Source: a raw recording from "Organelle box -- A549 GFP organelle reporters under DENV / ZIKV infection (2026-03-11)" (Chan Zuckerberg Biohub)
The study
Live human A549 lung adenocarcinoma cells, each well carrying one of six GFP-tagged organelle markers, were imaged in 3D on a spinning-disk confocal in two uninfected wells, a Dengue-virus well and a Zika-virus well, as a general collection on organelles under infection.

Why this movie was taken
It is one of 9 fields with this marker from Zika well D4; Dengue (C4) and uninfected (A4, B4) wells were filmed for comparison. It was not chosen for what it shows and may be uneventful. Left: GFP-tagged RPL36, a ribosome marker, as a maximum projection that may not span the cells' whole depth, gamma 0.7, brightest parts possibly saturated. Right: label-free phase of the same field, one plane. 0.353 µm per pixel. Four frames, at 0, 6, 12 and 18 h after the first; filming began a few hours after virus was added (exact time and dose not given). No channel reports which cells are infected. Cells can move, divide or detach unseen between frames. Contrast is fixed; bleaching, drift and focus are uncorrected. Fields of one well may overlap and are not independent replicates.

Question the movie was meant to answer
Do the RPL36 signal's distribution and brightness, or the cells' shape and number, change over 18 h in the Zika-virus well, and if so, how does that compare with the other wells?

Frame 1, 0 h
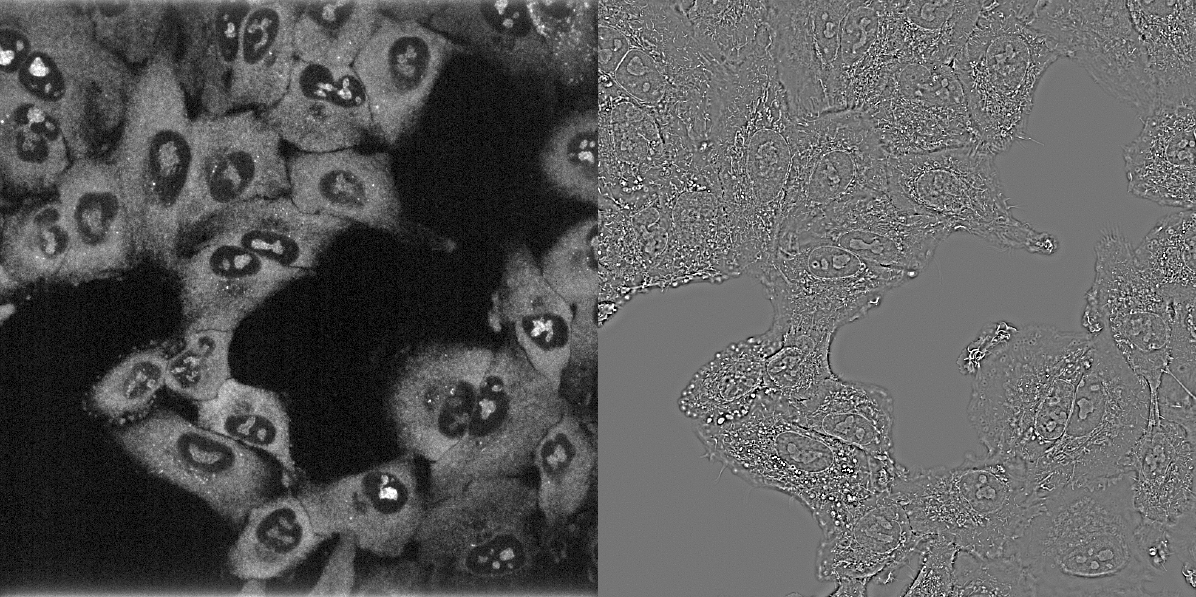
The cells are making and using ribosomes, and RPL36 shows both ends of that pathway. This large-subunit protein is made in the cytoplasm, imported into the nucleus and built onto ribosomal RNA in the nucleolus, then exported within pre-60S particles. The signal fits that route: bright, irregular nucleoli, dark nucleoplasm where little accumulates, and an even cytoplasm full of ribosomes. Free tagged protein may add to it.

Zika brings a positive-strand RNA but no ribosomes, so it must translate its polyprotein on the host's, at the ER. In other work, flaviviruses dampen host translation, remodel perinuclear ER and send some capsid to nucleoli, so the filming asks whether ribosome distribution, supply or cell survival shifts.

At this point, hours after virus addition, most cells look healthy: they are flat and attached in sheets with open gaps, and one at a gap margin holds a long, thin process. Nucleolar brightness differs between neighbours, which could reflect tag expression, growth state or cell cycle. Some cytoplasm has small patches poor in RPL36, probably organelle-filled areas; early viral compartments cannot be excluded. One cell at the lower cluster's edge is studded with round, refractile bodies, perhaps blebs or vesicles, suggesting possible stress. Nothing identifies which cells are infected.

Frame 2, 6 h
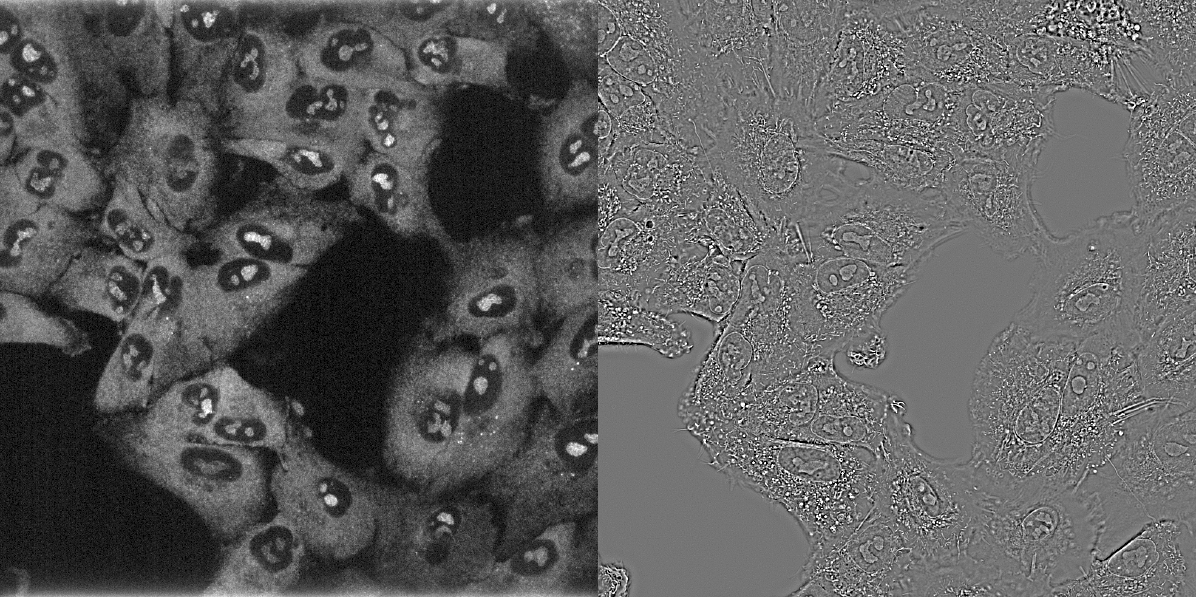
The cells are still crawling, spreading and apparently making ribosomes. Neighbours have pushed into the open space, and thin sheets now join the two cell groups, splitting the once-continuous gap in two and leaving about 6,000 of its 8,500 µm² free of RPL36. The cell with the long process no longer extends it, which fits a trailing tail being retracted. Several cells have gathered where the bridge was narrow; crawling explains this most simply, though divisions between frames could contribute.

RPL36 keeps its layout of bright nucleoli, dark nucleoplasm and filled cytoplasm. The cytoplasm is dimmer by roughly a tenth or less, which bleaching or thinner, more spread cells could explain, while nucleoli have not dimmed. The paired nuclei beside the gap keep nearly the same nucleolar shapes, so they probably have not passed through mitosis, which dismantles nucleoli. One nucleus among the upper-left cells now shows weak nucleolar contrast, perhaps from lower ribosome production, or from focus or overlap.

The bead-studded cell is no longer obvious; it may have recovered or moved. One cell at the top edge now looks coarsely granular, possibly stressed. Neither identifies infection.

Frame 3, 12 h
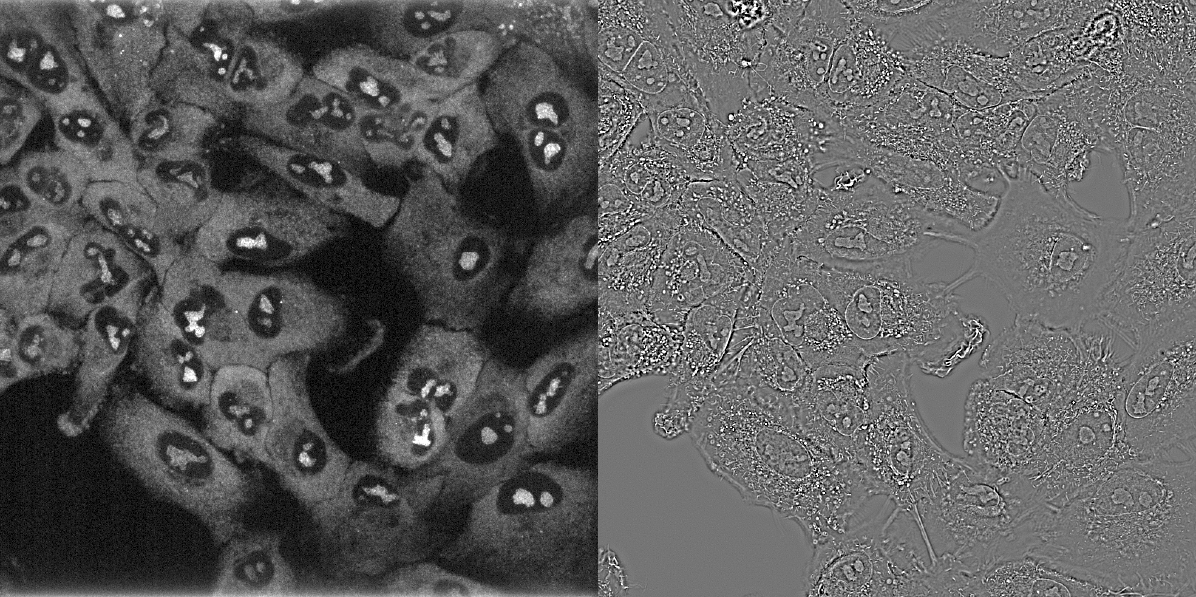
The cells are still migrating and closing the gap, and several now show RPL36-poor zones pressed against indented nuclei. Beside the gap, two neighbouring nuclei have moved apart with a cleft between their cells, while a thinly spread cell with one compact nucleolus extends toward the opposite sheet. The crescent of RPL36 signal in the gap matches a rough structure in phase at one cell's front, probably a thick ruffle on a lamella too thin to register, though it could be a detached fragment.

In the central-left cluster, rounded dim patches sit against curved nuclei. They are only modestly poorer in RPL36 than the cytoplasm around them, and phase shows them packed with granules, so they are organelle-crowded rather than empty. In other work, Zika concentrates ER and cytoskeleton beside the nucleus [PMC10754076; PMC10766649], and such a compartment might press on it. A large Golgi or overlapping cells could look similar, and lobed nuclei were already present at 0 h. One upper cell's nucleus is so strongly lobed that it looks beaded; probably the same cell had a beaded nucleus at 6 h, so this may be an old nuclear abnormality.

Nucleoli remain bright, giving no sign of general loss of ribosome assembly. The granular top-edge cell looks more compact, perhaps dying, and a second refractile body at the upper-left edge lies beside small bright RPL36 remnants, but most cells remain attached.

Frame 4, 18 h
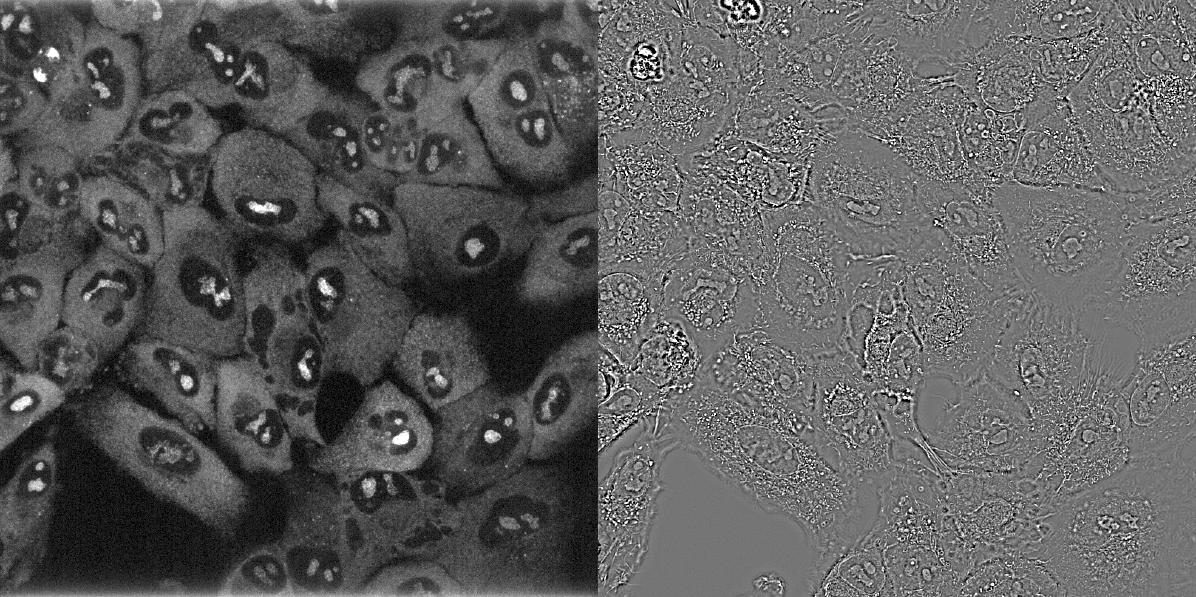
The cells have nearly filled the central gap, while at least two have developed what look like large vacuoles. The thin cell with the two-part nucleolus, apparently smooth at 12 h, has probably moved up between its neighbours and is now riddled with rounded, RPL36-poor spaces with strong phase outlines, the largest a merged chain about 20 µm long. Similar spaces surround a nucleus in the lower sheet, and an upper-left cell has become ragged, with RPL36-poor channels. The spaces hold far less RPL36 than the cytoplasm but more than the open gap, so most probably lie within or under cells. In other work, Zika swells ER-derived vacuoles in a paraptosis-like death [PMC6971992]; swollen endosomes, general stress or gaps between overlapping cells remain possible. Similar vacuolated cells appear at 18 h in another Zika field and a Dengue field but not clearly in two uninfected fields, so they may accompany infection but are not Zika-specific.

Both vacuolated cells' nuclei keep bright nucleoli, so ribosome assembly has not visibly collapsed. Cytoplasmic RPL36 has faded gradually, to about a fifth or more below 0 h, while nucleoli have not; bleaching alone should dim both, so thinner or fewer-ribosome cytoplasm is possible.

The crescent is gone and its cell has spread forward, favouring a ruffle. The two crowded cells across the gap have separated. The beaded nucleus now looks like several separate pieces with nucleoli. At upper left, very bright compact RPL36 beside a new refractile body suggests a dying cell or debris; the earlier refractile body persists.

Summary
RPL36 is made in the cytoplasm, enters the nucleus, joins ribosomal RNA in the nucleolus and returns in large ribosomal subunits. Bright nucleoli, dark nucleoplasm and filled cytoplasm fit that cycle in all four frames, although a steady pattern does not measure ribosome production or translation. Zika must translate its RNA on these same ribosomes.

At 0 h the cells formed attached sheets around open gaps. By 6 h they had crawled and spread into a bridge that split the main gap. At 12 h they were still closing it, some with RPL36-poor zones beside indented nuclei, and a crescent at one front was probably a ruffle. By 18 h the cells had nearly filled the central gap, and at least two held what look like large vacuoles while keeping bright nucleoli. Two compact, refractile bodies at 18 h, one already there at 12 h, were probably dying cells or debris. Most cells stayed attached.

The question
The movie answers partly. RPL36 keeps its nucleolar and cytoplasmic layout from 0 to 18 h. Its cytoplasmic signal fades gradually, by about a fifth or somewhat more, while nucleoli do not dim. The two other Zika fields measured also fade by about a fifth, a Dengue field by 6 to 17% and two uninfected fields by almost nothing to 17%, depending on field and measure, so fading does not cleanly separate the wells. Locally, RPL36-poor zones beside nuclei are noticeable at 12 h, and large RPL36-poor spaces appear at 18 h. Cells spread and rearrange throughout: RPL36-free area shrinks from about 34 to 14% of the field, and it also shrinks in both uninfected fields. Visible nuclei, including those cut by the edge, rise from about 32 to 47 by eye, so there is no net loss, but migration and division cannot be separated.

Vacuolated cells are the clearest difference between wells. They appear by 18 h here, in another Zika field and in a Dengue field, but not clearly in two uninfected fields. That links them to the virus wells, not to Zika alone, and with one well per virus, few fields and infected cells unmarked, it cannot show that infection caused them.

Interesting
First, vacuolated cells keep bright nucleoli at 18 h. Vacuolation may therefore precede nucleolar failure, as in a paraptosis-like process [PMC6971992], or be unrelated stress. Its presence with Dengue too would fit a shared flavivirus or stress response. I am fairly sure of the spaces, unsure of their origin. ER and endosome markers, viral envelope staining and minute-scale imaging across all wells would test this.

Second, some nuclei are lobed or curved around RPL36-poor cytoplasm, most noticeably at 12 h. Viral replication compartments or a large Golgi could press on them, but lobing was present at 0 h and lobed or multi-part nuclei also occur in uninfected cells, so confidence in a viral cause is low. Staining for double-stranded RNA, NS3, Golgi and lamin would separate these.

Third, what is probably the same cell at the lower-left gap margin keeps a broad, relatively dim nucleolus throughout, while many neighbours hold compact, bright ones. This could mean lasting differences in ribosome production, or only in tag expression. Confidence is moderate for the pattern, low for the cause. A 5-ethynyluridine pulse with fibrillarin staining would test it.

